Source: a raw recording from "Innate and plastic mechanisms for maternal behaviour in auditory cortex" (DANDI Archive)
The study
The authors image calcium in excitatory or inhibitory neurons of the auditory cortex of female mice while playing pure tones, recorded pup distress calls and calls morphed to be faster or slower. They ask how much of the cortex's sensitivity to pup calls is innate, and how co-housing with a mother and litter, and oxytocin, affect it.

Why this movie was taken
It is one of many recordings collected to compare sound responses across animals, sounds and stages of experience. This one is a baseline session in a pup-naive virgin female (C57BL/6), before co-housing; she was later co-housed during playback of slowed calls. Pure tones in half-octave steps were played, but sound times are not stored, so no event can be tied to a tone. One grey panel shows in vivo two-photon imaging of a calcium indicator (type not recorded) in excitatory neurons; a cell brightens as calcium rises with firing. Imaging ran at 3.9 frames per s; the clip is an excerpt (raw frames 463-696 of 1450), 0 to 59.14 s. Frames are a running mean of 3 (0.8 s), which blurs fast onsets, and lightly smoothed, with fixed contrast. Motion and bleaching are not corrected; scale is unknown, and the view may be rotated or mirrored. The excerpt was not chosen for its content and may be uneventful.

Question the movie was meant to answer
Which cells, if any, change in brightness during the tone session, when, for how long, and do they change together or separately?

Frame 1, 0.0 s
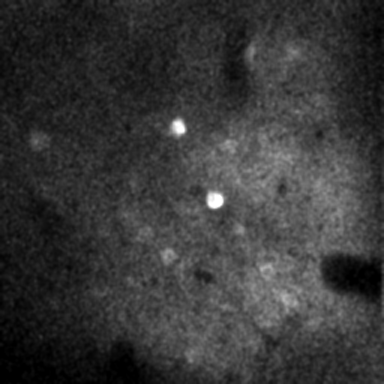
These are excitatory neurons in the auditory cortex of a pup-naive virgin female, sitting in a felt of their own axons and dendrites, the neuropil, which supplies the diffuse glow between cell bodies. When thalamic and local inputs drive a neuron to spike, voltage-gated channels admit calcium, the indicator binds it and the soma brightens, then fades over roughly a second or more as calcium is pumped out. In mouse auditory cortex, neighbouring cells often prefer different frequencies and respond sparsely and unreliably, so half-octave tones should recruit scattered cells rather than the whole field. The session gives a baseline of that tuning before co-housing.

At this moment most of the population looks quiet: a few somata stand faintly above the neuropil, some as rings, as expected when indicator fills cytoplasm but not the nucleus. Two compact cells are far brighter and filled throughout. They could be firing strongly, but filled, saturated somata are also typical of overexpressing or unhealthy cells with indicator in the nucleus and chronically high calcium; only a change over time can separate these. Blood vessels, which carry no indicator, probably make the large dark gaps, and vessels overhead may shade the dim margins. Small dark spots may be unlabelled somata or capillaries.

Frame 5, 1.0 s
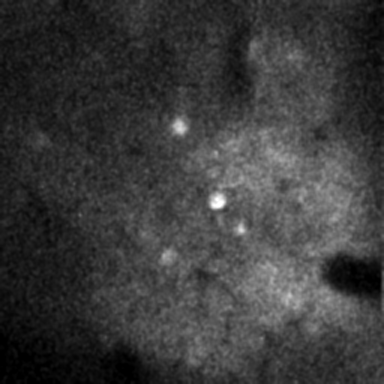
The tissue has probably moved a little in depth, so this second says more about brain motion than about firing. The two brightest neurons dim, the upper one more, while a small neuron beside the lower one turns from a faint smudge into a compact bright spot, from about 0.5 s onward. Taken alone, that would look like one cell's calcium rising as its neighbours' decay. But structures that cannot report calcium change too: small unlabelled dark spots fade, a ring-shaped soma near the large vessel loses its outline, and a thin process, probably a dendrite or axon, and small bright points come into view near the lower bright cell. An axial shift, perhaps from the animal moving, would swap cell bodies and neurites in and out of the optical section in this way.

A true transient in the small neuron remains possible, but it would need to rise and fall while its surroundings hold still. The bright pair's dimming likewise does not settle whether they are active or chronically calcium-loaded.

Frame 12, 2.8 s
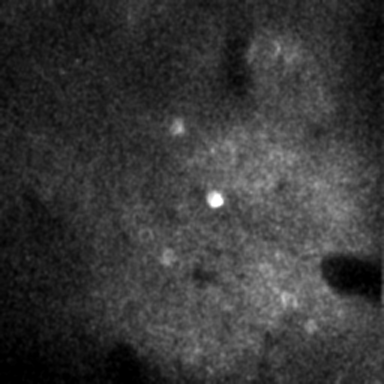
The neuropil brightens across nearly the whole field for about a second, peaking near 2.0 s some 10% above its running level. Neuropil glow pools calcium from many axons and dendrites, so a brief volley of shared input to the region could do this; in mouse visual cortex such fluctuations are strongly correlated over at least 200 µm (PMC5519560). A depth shift is a rival, because a compact point above the lower bright neuron and a thin process beside the vessel also appear only briefly.

The upper bright neuron keeps losing signal smoothly through this episode, which suits calcium being cleared after firing that began before the clip. The lower bright neuron dips near 1.3 s and is evenly filled again by 2.0 s, staying so to 2.8 s. That rise could be renewed firing, arriving with the neuropil rise, or recentring in the optical section.

The small neuron fades from 1.0 s and is nearly gone by about 2.0 s. A rise and fall lasting over a second suits a calcium transient, but its surroundings did not hold still. Small rings, probably somata cut through their indicator-free nuclei, sharpen elsewhere, as refocusing would produce.

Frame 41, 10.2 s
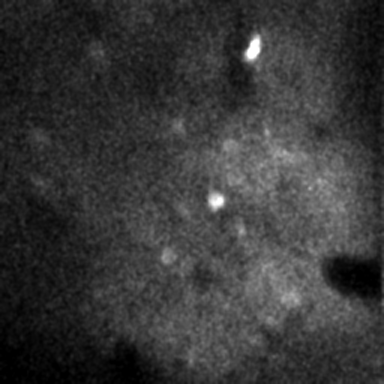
Several neurons probably share an input at about 4.6 s and then follow their own courses. The lower bright neuron dims until 4.1 s, then jumps back to saturation within about half a second. A small neuron beside it and a compact point above it, perhaps a neurite, begin to rise in the same quarter-second, peak near 5.1 s and fade over the next 2 to 3 s. The neuropil brightens by some 4% at the same time. Focus is unsteady then, but the upper bright neuron keeps fading smoothly, so a depth shift alone is unlikely to explain onsets this large. Real calcium transients are the better explanation, and permanent calcium loading looks less likely for the lower neuron.

That neuron stays saturated to about 9.5 s and only then begins to dim. Five seconds of brightness probably mean repeated spiking. The upper bright neuron meanwhile declines towards a pale soma, with a time constant of about 2 s, as calcium would during clearance.

An elongated structure on the margin of the upper dark gap shows a small bump at 6.7 s, jumps to saturation between 7.9 and 8.7 s and stays there. It is probably a soma or thick dendrite of a strongly active neuron. Without tone times, evoked and spontaneous firing cannot be separated.

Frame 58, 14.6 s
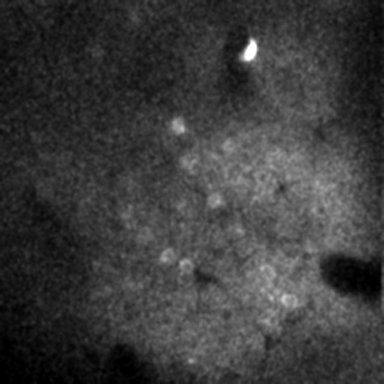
Two large signals follow opposite courses while smaller cells fire at staggered times. The lower bright neuron's calcium falls steadily from 10.2 s until it is only a pale soma at 14.6 s. The fall is close to a single exponential with a time constant of about 3 s, so slow clearance after the last spikes may suffice. The elongated structure beside the upper gap stays saturated throughout, probably from continued firing, though saturation would hide any separate transients.

A soma above the lower bright neuron brightens abruptly from 11.8 s, peaks at 12.5 s and declines by 13.8 s. The small central neuron, next to the lower bright one, rises over about 11 to 12 s with a short taper, then fades. The upper bright neuron stays faint until it rises briefly at 14.6 s. That last rise is less clearly independent, because the neuropil starts to brighten across the field from about 14 s.

Several ringed somata beside the large vessel also stand out at 14.6 s, but small dark gaps sharpen with them, so refocusing probably contributes. A thin neurite clear at 11.0 to 11.8 s then blurs away, from activity or drift.

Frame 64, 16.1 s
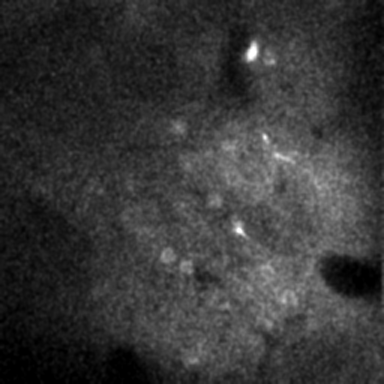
The neuropil brightens over the entire field, peaking about 11% above its running level at 15.1 s and settling within a second, the largest shared rise so far. Probably many axons and dendrites are active together. Reference somata such as the round one nearby do not brighten with it, which argues against a change in illumination, although a depth shift cannot be fully excluded.

One ringed neuron next to the small dark gap gives a clean sign of brief firing in this window. Its calcium signal jumps by 14.8 s, peaks at 15.1 s with the neuropil and fades with a time constant of about 1 s, while the similar soma beside it changes little. A short spike burst would produce this fast rise and slower clearance, and the timing suggests that it may share the neuropil's drive. A small structure beside the saturated elongated one appears at the same moment.

The central small neuron brightens more steadily, from faint at 14.6 s to bright at 16.1 s, and shows a tapering process, probably the base of a dendrite. Neurite segments emerge from the neuropil above by 15.9 s; they could be one active dendrite or axon crossing the plane. The upper bright neuron's small rise has faded.

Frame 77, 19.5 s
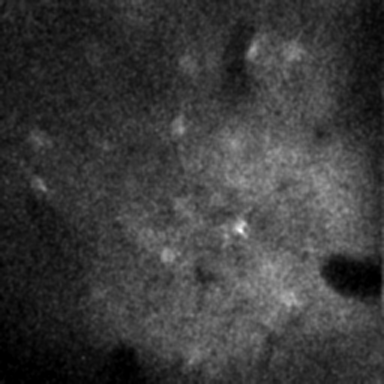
The elongated cell beside the upper dark gap finally clears its calcium: it stays saturated to about 16.4 s, then dims smoothly to a pale outline by 19.5 s, with a time constant near 1.2 s. A smooth fall after eight seconds of saturation suits the end of prolonged firing. Next to it a soma and a thin curved process, probably a dendrite, brighten at 17.2 to 18.9 s before the process vanishes, so either a second neuron becomes active as the first falls quiet or the slice has shifted in depth.

The nearby neurite segments join into one continuous process by 16.6 s and are gone by 17.9 s, supporting a single neurite crossing the plane.

A ringed neuron beside the central neuron brightens by 16.6 s, peaks at about 17.2 to 17.4 s and is a smudge by 17.9 s. That suits a brief spike burst, although rings near the large vessel sharpen with it. The central neuron stays bright but loses its taper, and two cells emerge separately at the far margin, one near 17.5 s and one near 19 s. The neuropil stays level until about 19 s, then begins to brighten across the field.

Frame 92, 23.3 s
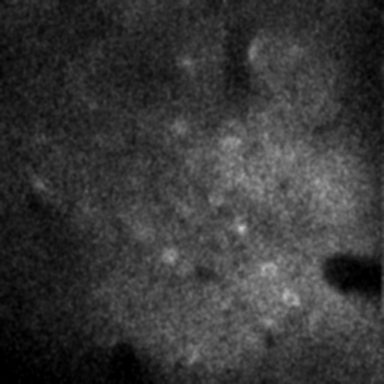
The neuropil brightens across most of the field at 19.7 to 20.0 s, by some 7 to 9% for about a second, and again weakly near 22.5 s. During the first rise a small cell with a tail, right beside the central neuron, brightens from 19.5 s, peaks at 20.2 s and fades by 21.5 s. The coincidence suits shared input, but a depth shift could bring both about.

The central neuron is already dimming then. It is nearly lost in the neuropil by 22.0 to 22.5 s and returns as a compact spot at 23.3 s. A slow fall and a rise within 0.8 s suit clearance followed by new spikes, and the round soma nearby stays visible throughout. Its change from ragged to compact, however, suggests that depth shift contributes.

A soma beside the upper dark gap rises to a peak at 21.0 s and holds its signal to about 22.5 s, and a far-margin cell stays bright over a similar span, each with its own onset, suggesting separate drive. Rings near the large vessel sharpen by 23.3 s, while the elongated structure thins to a curved rim, more likely a changed optical section.

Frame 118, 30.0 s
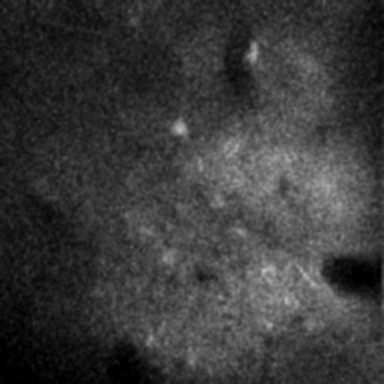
The upper bright neuron of the opening seconds, below the upper dark gap, fires again and gives the clearest transient so far. Its soma is barely above the neuropil to 24.3 s, rises within about half a second to saturate by 25.3 s, stays saturated to about 27 s, then declines to 30.0 s without reaching its starting level. It keeps its position while the round soma nearer the centre and the large vessel change little, so a depth shift is unlikely to explain it. A strong spike burst followed by slow calcium clearance fits. Its return from a pale soma also shows that its brightness at 0 s was activity, not permanent calcium loading. A faint oblique line pointing toward it at 25.6 s could be its dendrite, but the link is a guess.

The central cell fades as this neuron rises, then reappears at 26.6 s beside a second spot with a tail; both are mostly gone by 27.6 s. They could share input or be one process crossing the plane. The elongated cell beside the upper gap rebrightens weakly at 29.7 s, and a neurite emerges beside the large vessel at 30.0 s, from activity or drift. The neuropil stays nearly level during the burst, so this strong firing remains local to one cell.

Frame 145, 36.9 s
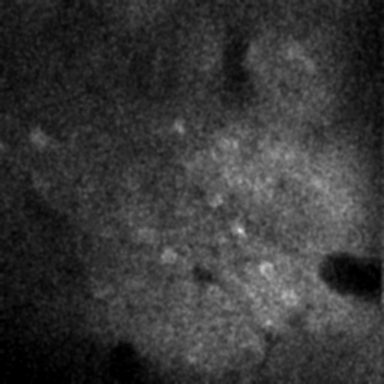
The central neuron probably fires another burst. Its calcium signal climbs from a pale smear at 30.0 s to a saturated soma at 32.3 s, then drops by 33.3 s and lingers to 34.6 s, while the round soma nearby stays visible throughout. A companion spot beside it at 31.2 s is faint by 32.3 s, so the two do not rise together.

The central cell's loss at 35.8 s and return at 36.9 s is weaker evidence: the round soma and the ring near the large vessel blur and resharpen with it, and the tissue slips sideways at 35.6 s, which points to brief brain motion. The neuropil brightens by about 8% at that moment, so that rise is doubtful as neural activity. An earlier shared rise of about 6%, at 30.5 s, comes without such a slip and is a better candidate for common input.

The upper bright neuron keeps dimming over roughly 10 s since its peak. The fall follows a single exponential with a time constant of about 3 s. Half-decay of 1.8 ± 1.1 s is reported for one virally expressed indicator, GCaMP6s (PMC4177405), so slow clearance from a high peak could account for it without further spikes. A branched process beyond the gap, probably dendritic, stands out at 32.3 s, and two far-margin somata brighten at different times.

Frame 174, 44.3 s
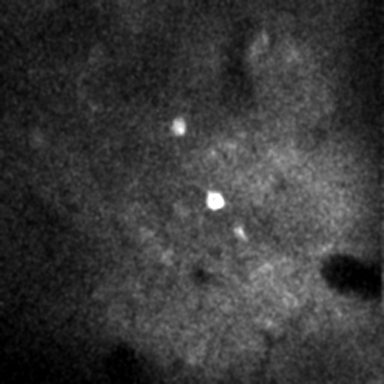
The lower bright neuron of the opening seconds fires in two separate bursts, the clearest repeated activity so far. Its soma is barely visible at 36.9 s, a bright ring at 38.1 s, and fades to a pale disc by 40.5 s, as calcium would during clearance. It stays pale to 43.0 s, then rises from a ring to saturation by 44.3 s in the same place. The vessels move little, so a depth shift is unlikely to cause changes this large. The dark nucleus during its rise shows that this neuron is not permanently filled with indicator; its filled look at the peak probably comes from saturation.

The central cell brightens with the first burst, rising from about 36.9 s, and is bright again at 43.5 s, slightly ahead of the second. So the two cells may share input, but the central cell also varies at other times and drifts in focus. The upper bright neuron rises at 41.7 s, with the lower one still pale, peaks near 43.3 s and stays bright to 44.3 s.

A soma with a process beyond the upper gap peaks at 38.1 to 39.4 s, so several cells rise near 38 s while the neuropil stays level. A small neuropil rise near 40.2 s, about 5%, accompanies none of the large bursts.

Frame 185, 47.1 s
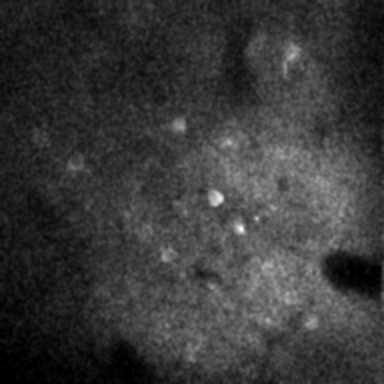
The lower bright neuron is now clearing its calcium: its saturated soma falls steadily from 44.3 s to a moderately bright disc at 47.1 s, as expected once spiking stops or tapers. The upper bright neuron dims over the same seconds. Since it brightened about two seconds earlier, its parallel fall need not mean shared input; both simply clear calcium with similar time constants of roughly 3 s.

The central cell fades almost into the neuropil by 46.6 s and returns as a compact bright spot by 47.1 s. A new burst would rise this fast, but depth shift is a strong rival. An oblique neurite appears at 46.1 s, fragments by 46.6 s and is gone by 47.1 s, while a row of points beside the central cell, probably a beaded neurite, emerges and fades. Two more somata also surface by 47.1 s.

The soma with a process beyond the upper gap reappears at 46.1 s and persists, from either cause. The neuropil shows no shared rise.

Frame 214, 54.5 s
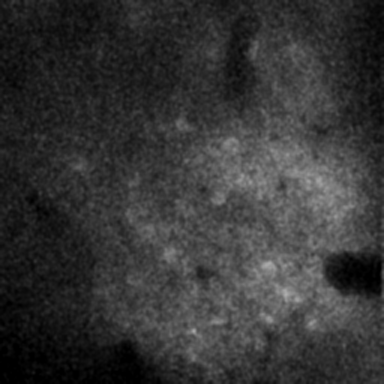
The strongly active neurons fall quiet while a far-margin neuron fires. The lower bright neuron keeps dimming in place, from a bright disc at 47.1 s to a faint ring at 54.5 s. Its fall over about 10 s is close to one exponential with a time constant of 3 to 4 s, so slow clearance from a saturated peak can explain most of it; a tapering train of spikes could add to it but is not required. The upper bright neuron fades in parallel at a similar rate, and the soma beyond the upper gap is lost by 50.7 s. The central cell dims sharply by 48.4 s and is gone by 49.7 s, compatible with a brief burst or a passing depth shift.

The far-margin soma, faint at 49.7 s, becomes a bright ring at 50.7 s, dips slightly, stays raised through 53.3 s and fades by 54.5 s. The tailed cell beside the central neuron rises briefly near 52.5 s, and a soma below the large vessel stays raised from about 47 to 54 s. The differing onsets suggest separate drive.

Short neurite segments appear briefly at 48.4 and 52.0 s, from activity or drift. By 54.5 s the dark gaps have changed shape and the round soma blurs, so depth shift probably deepens the final fading. The neuropil shows no clear shared rise.

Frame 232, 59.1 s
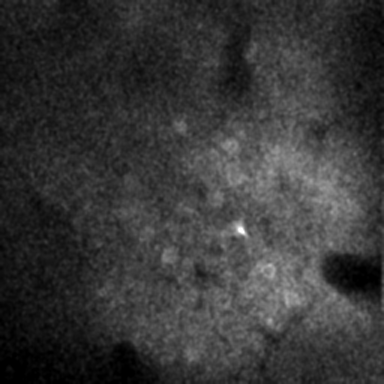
The central neuron probably regains calcium abruptly after several seconds in which the population stays mostly quiet. It is lost in the neuropil through 57.6 s, a pale spot by 58.4 s and saturated with a short taper at 59.1 s. So fast a rise suits a spike burst, but the clip ends before any decay can test this. A companion spot with a tail also appears at 58.4 s and fades as the central cell saturates, the same order seen at 31 to 32 s. That repeat weakens the burst reading for this cell, because the optical section sweeping through an oblique process could reproduce it. The ringed soma nearer the large vessel also blurs at 57.6 s and sharpens by 59.1 s, so depth is still shifting.

A thin neurite crosses the brighter neuropil at 56.1 to 56.8 s and vanishes by 57.6 s, from activity or drift. The neuropil shows no clear shared rise here. Overall, the largest transients in this excerpt are local and mostly staggered, lasting about one to ten seconds, while earlier neuropil rises and a few coincident onsets point to some shared drive. Nothing links either to particular tones.

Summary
Excitatory neurons in auditory cortex load calcium when synaptic drive makes them spike, and the indicator reports this until it is cleared. Two neurons dominate this excerpt. The upper bright neuron, below the upper dark gap, is already fading at 0 s, rises slightly at 14.6 s and fires strongly at about 25 and 42 s. The lower bright neuron is bright at 0 s, jumps back to saturation at 4.6 s and holds it to about 9.5 s, then bursts at about 38 and 44 s. Each returns to a pale soma in the same place between events. A structure beside the upper gap is saturated from about 8.5 to 16.4 s, and a far-margin neuron fires from about 50 to 54 s. Shorter events occur in other cells, including a ringed soma at 15.1 s and another at 17.4 s. The small central neuron, beside the lower bright one, brightens many times. Behind these cells the neuropil repeatedly brightens across most of the field, by about 4 to 11% for about a second. Depth shifts confuse many smaller changes.

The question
Several cells change brightness, for about one to ten seconds, and the largest signals change mostly separately. The upper neuron fires alone of the pair at 25 s and the lower alone at 38 s; near 44 s both are bright, but the upper rose about two seconds earlier. Some changes are shared. At 4.6 s the lower bright neuron, a small neighbour and a compact point rise within the same quarter-second, with a weak neuropil rise. At 15.1 s the ringed soma peaks with the strongest neuropil rise. Shared neuropil rises also occur at 2.0, 20, 30.5, 35.6 and 40.2 s; the one at 35.6 s coincides with a sideways slip and may be motion. The large bursts at 25, 38, 42 and 44 s come without one. The small central neuron's changes remain uncertain because focus drifts. Without sound times, none can be called tone responses.

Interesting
1. The neuropil rises could be common synaptic input, perhaps tone-driven, or an arousal fluctuation. In mouse visual cortex, neuropil responses are more reliable than those of neighbouring somata and coherent over at least 200 µm (PMC5519560). Several rises here lie roughly 5 s apart, but so few events do not establish a rhythm. Confidence is moderate that they are real and low on cause, since depth shifts or blood-flow changes could contribute. Tone times and a simultaneous calcium-insensitive marker would test this.

2. The two bright neurons take about 10 s to fade after strong bursts, yet their falls are close to single exponentials with time constants of about 2.3 to 3.5 s. Similar values after different bursts favour slow indicator and calcium clearance over prolonged spiking. Half-decay of 1.8 ± 1.1 s is reported for virally expressed GCaMP6s (PMC4177405), but the indicator here is not recorded. Other cells fade within 1 to 2 s, so burst size or expression level may differ. Confidence is moderate. Cell-attached recording during imaging would separate these causes.

3. The small central neuron is narrower than nearby somata and often tapers. It may be a dendrite of a neuron outside the plane, so its signal could be dendritic calcium or an oblique process moving through focus. Confidence is low to moderate. A depth stack would show its shape, and multi-plane imaging would show whether it brightens with a parent soma.

